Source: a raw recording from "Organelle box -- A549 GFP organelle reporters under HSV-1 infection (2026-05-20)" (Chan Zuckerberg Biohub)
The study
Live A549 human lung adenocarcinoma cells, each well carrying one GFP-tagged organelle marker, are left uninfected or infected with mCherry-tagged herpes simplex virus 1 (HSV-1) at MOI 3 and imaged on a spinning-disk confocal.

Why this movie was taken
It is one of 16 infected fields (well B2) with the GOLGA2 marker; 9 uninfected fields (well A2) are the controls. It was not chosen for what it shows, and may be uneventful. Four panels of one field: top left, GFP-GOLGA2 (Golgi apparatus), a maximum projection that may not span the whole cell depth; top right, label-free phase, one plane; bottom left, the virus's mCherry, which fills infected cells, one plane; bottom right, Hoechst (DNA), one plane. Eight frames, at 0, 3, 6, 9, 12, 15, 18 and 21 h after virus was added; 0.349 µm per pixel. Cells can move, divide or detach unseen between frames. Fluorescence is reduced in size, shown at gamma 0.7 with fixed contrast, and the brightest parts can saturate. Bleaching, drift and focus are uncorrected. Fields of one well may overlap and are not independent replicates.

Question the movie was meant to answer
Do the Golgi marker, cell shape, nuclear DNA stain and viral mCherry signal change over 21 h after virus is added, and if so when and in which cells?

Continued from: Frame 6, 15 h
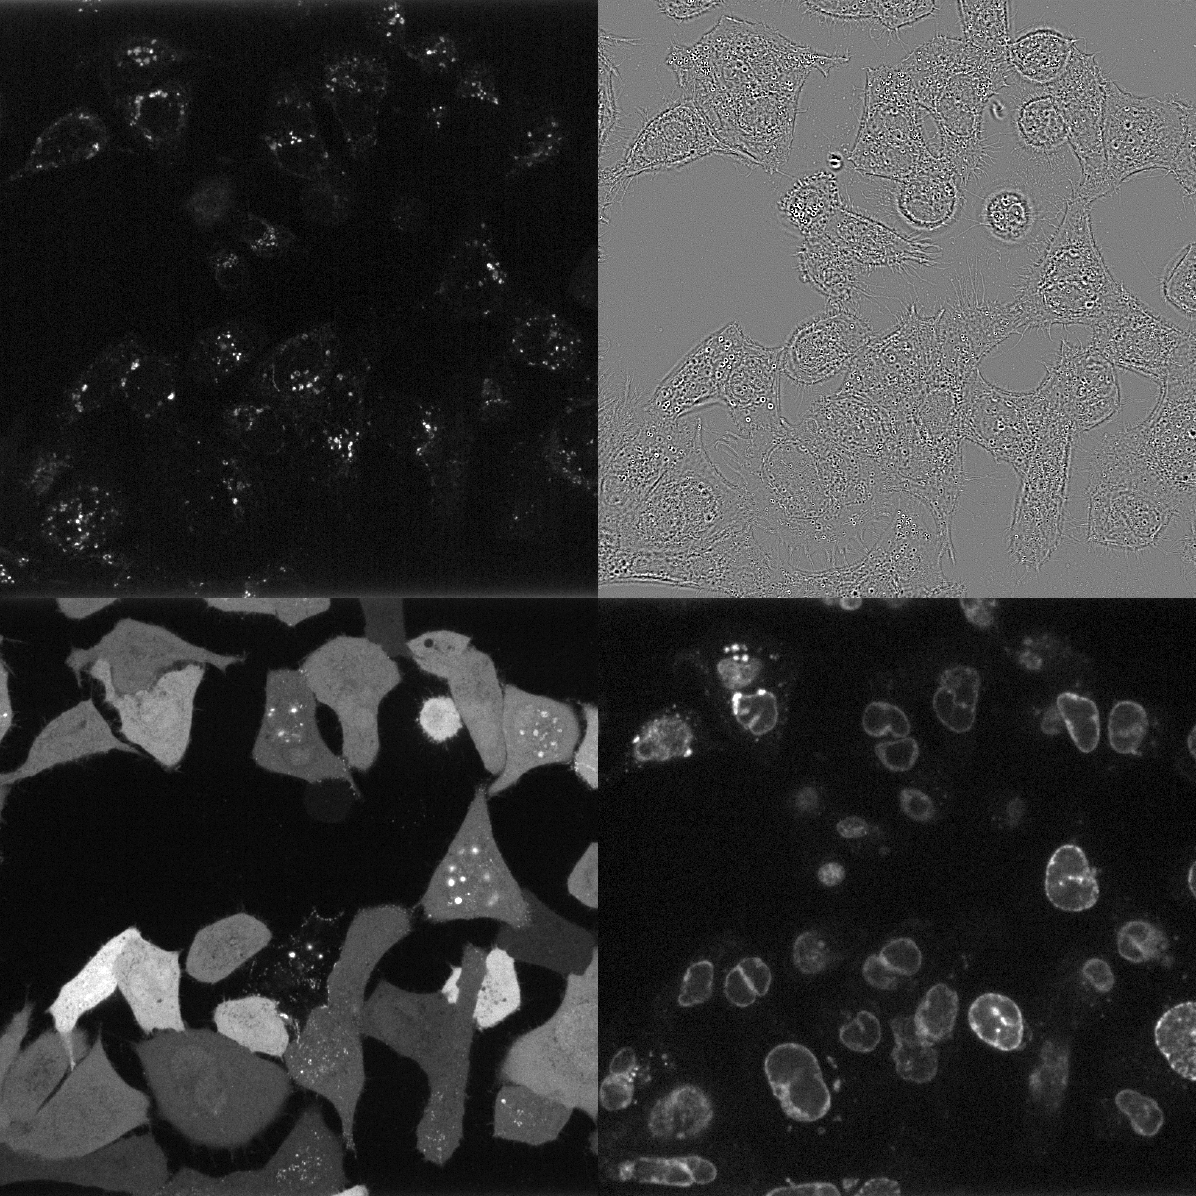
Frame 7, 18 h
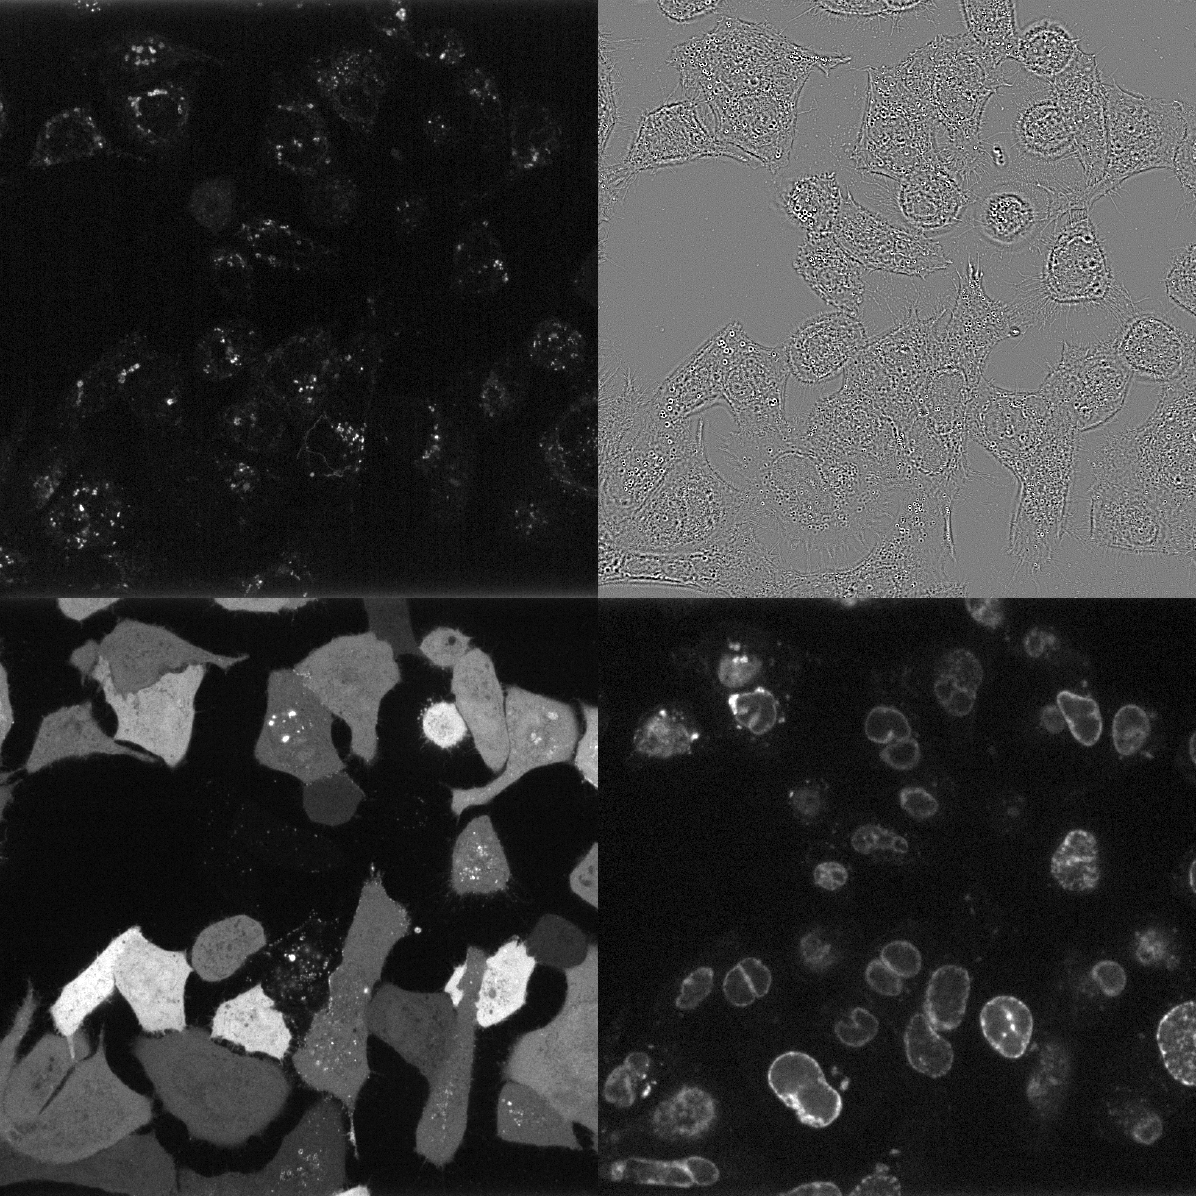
Infected cells are still contracting and letting go of their neighbours. A triangular positive cell at the right has pulled into a compact block, losing contact with cells above and below; its large mCherry foci have given way to smaller puncta, and its DNA is now coarse patches rather than a smooth rim. A dimly positive neighbour has rounded up, probably through weakened adhesion.

The mitotic cell's daughters no longer look clearly uninfected. DNA-poor holes now show in both nuclei, mCherry puncta and barely visible diffuse signal have appeared around them, and in the longer daughter GOLGA2 is strung along the cell instead of regathering. Late infection, perhaps from neighbours, could explain this, though nucleoli also exclude Hoechst and migration can stretch a Golgi. The longer daughter's nucleus is also lobed, with a small round body at one end, as faulty chromosome segregation could leave.

In the long lower-centre body, thin GOLGA2 tubules now curve from the puncta around the lower nucleus. Some uninfected cells also carry such threads, so tubulation need not be viral.

A clear cleft now divides the upper-right pair, favouring contact without fusion. The upper-centre and lower-centre bodies stay even and continuous around touching nuclei, which strengthens fusion there.

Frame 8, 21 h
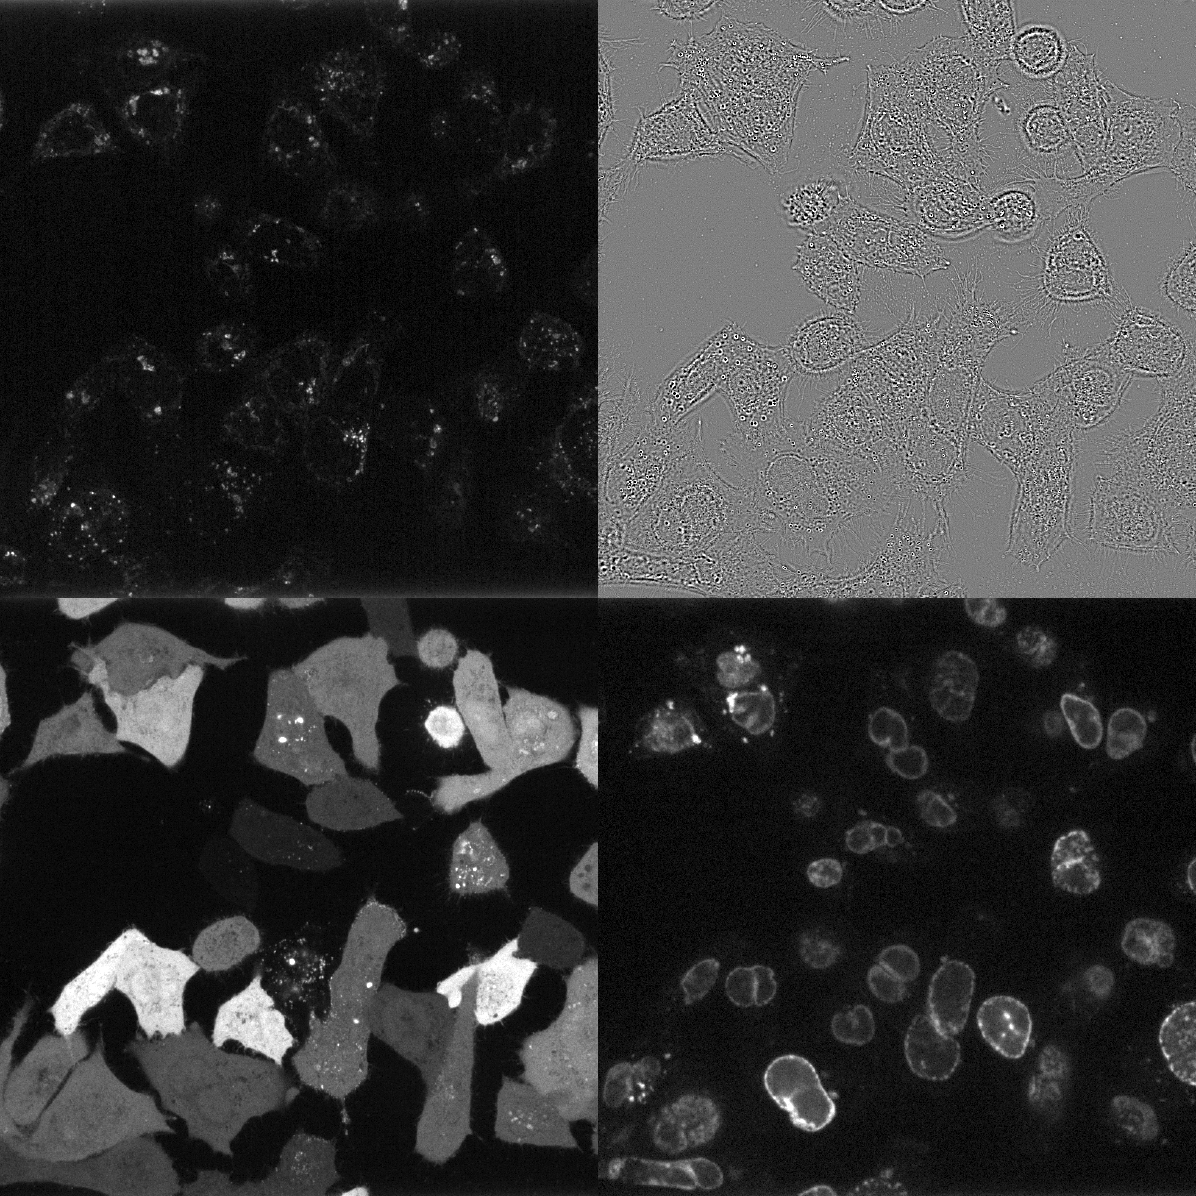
Late infection has now declared itself in both daughters of the mitotic cell. The longer one carries clear diffuse mCherry and its nucleus is a chain of round, DNA-poor lobes with bright rims, which replication compartments in a misshapen nucleus could give; its sister is only faintly positive. Their mother may have been in an early, non-blocking stage, or virus may have arrived after division. In other work a minority of HSV-1-infected cells do divide, and viral expression is slower afterwards (PMC5676043).

Retraction also continues. The large flat lower-centre cell has lost its broad lamella, leaving spiky, concave margins, and its GOLGA2 puncta are more scattered. An upper-right positive cell has rounded up, while the dim cell below the upper-centre pair has brightened and spread, so shape loss is not uniform. The rounded negative cell above the daughters has shrunk and lost most of its diffuse GFP, probably by dying and leaking.

The GOLGA2 tubules around the lower nucleus of the long body have gone, leaving a row of puncta on one side, but a short strand now lies beside its upper nucleus, so tubules remodel within 3 h. The upper-right pair's border is lost below while a cleft persists above; with nuclei still apart, fusion is unproven there.

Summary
A549 cells hold GOLGA2-marked Golgi stacks together beside the nucleus. HSV-1, from other work, takes over the nucleus for replication and Golgi-related membranes for assembly. At 0 h most cells were spread, with compact Golgi and textured chromatin. By 3 h many had retracted, before any mCherry was detectable; uninfected cells instead kept spreading. At 6 h about 10 of 35 nuclei showed mCherry, and the brightest pair had broken Golgi and DNA gathered at the nuclear rim. Expression reached about 25 of 36 by 9 h and 29 of 33 by 12 h, as DNA-poor interiors, consistent with replication compartments, became common and GOLGA2 broke into scattered puncta. Two pairs of neighbours merged into even mCherry bodies with touching nuclei, one by 12 h and one by 15 h, probably by fusion. One mCherry-negative cell was in mitosis at 12 h and had divided by 15 h; its daughters regathered GOLGA2 puncta, then became mCherry-positive by 21 h. Late on, some cells contracted or rounded, others stayed spread or re-spread, and one rounded negative cell shrank and lost GFP, probably dying.

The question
Largely answered for this field. All four readouts change. Cell shape changes first, at 3 h, in many mCherry-negative cells. At 6 h mCherry appears in a minority, alongside Golgi fragmentation and rim-like DNA in the upper-left pair. By 12 h most spread cells carry mCherry, and many show hollow nuclei and scattered Golgi; 15–21 h extends this to late cells, including the dividing cell's daughters. In three uninfected fields mCherry stays absent, gaps close, nuclei multiply (28–30 rising to 38–52, against 33 to 34 here), chromatin does not hollow and Golgi stays compact. Typical GOLGA2 cluster area, weighted to large clusters, falls here from about 34 to 5 µm² by 12 h but stays at 26 µm² or more in controls. Retraction, Golgi scattering and DNA rims therefore go with infection. Hoechst dimming alone does not: uninfected nuclei also fade, to 0.4–0.6 of their start by 21 h against 0.4 here, though more slowly at first. The order varies: some nuclei hollow before diffuse mCherry, and the mitotic cell's Golgi dispersal was probably not viral. Three-hour gaps and one well per condition limit the conclusion.

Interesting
1. The mitotic cell's daughters turned positive after division. Infection may have been too early to block mitosis, or virus may have arrived later from neighbours; in other work a minority of infected cells divide and express viral genes more slowly afterwards (PMC5676043). Their late positivity is clear; the route is uncertain and rests on one lineage. Imaging every few minutes with an early viral reporter, with and without neutralising antibody added after entry, would separate these.

2. The central cell, with two nuclei pressed together, had hollow nuclei and scattered GOLGA2 from about 12–15 h, yet mainly punctate mCherry through 21 h. It may replicate virus that expresses the reporter poorly, or contain neighbours' material. Confidence is moderate for the mismatch, low for its cause. ICP4 and ICP8 staining, viral DNA FISH and a lysosome marker would help.

3. The upper-centre cells looked crowded and granular at 6 h, then mostly re-spread at 9 h, and several became infected later, although two rounded again by 12 h. Early retraction, absent from uninfected fields, may therefore be a reversible response to virus or inoculum rather than commitment to death. Confidence is moderate, as identities across gaps are uncertain. Faster imaging of mock, UV-inactivated and live-virus wells with adhesion and caspase reporters would test it.

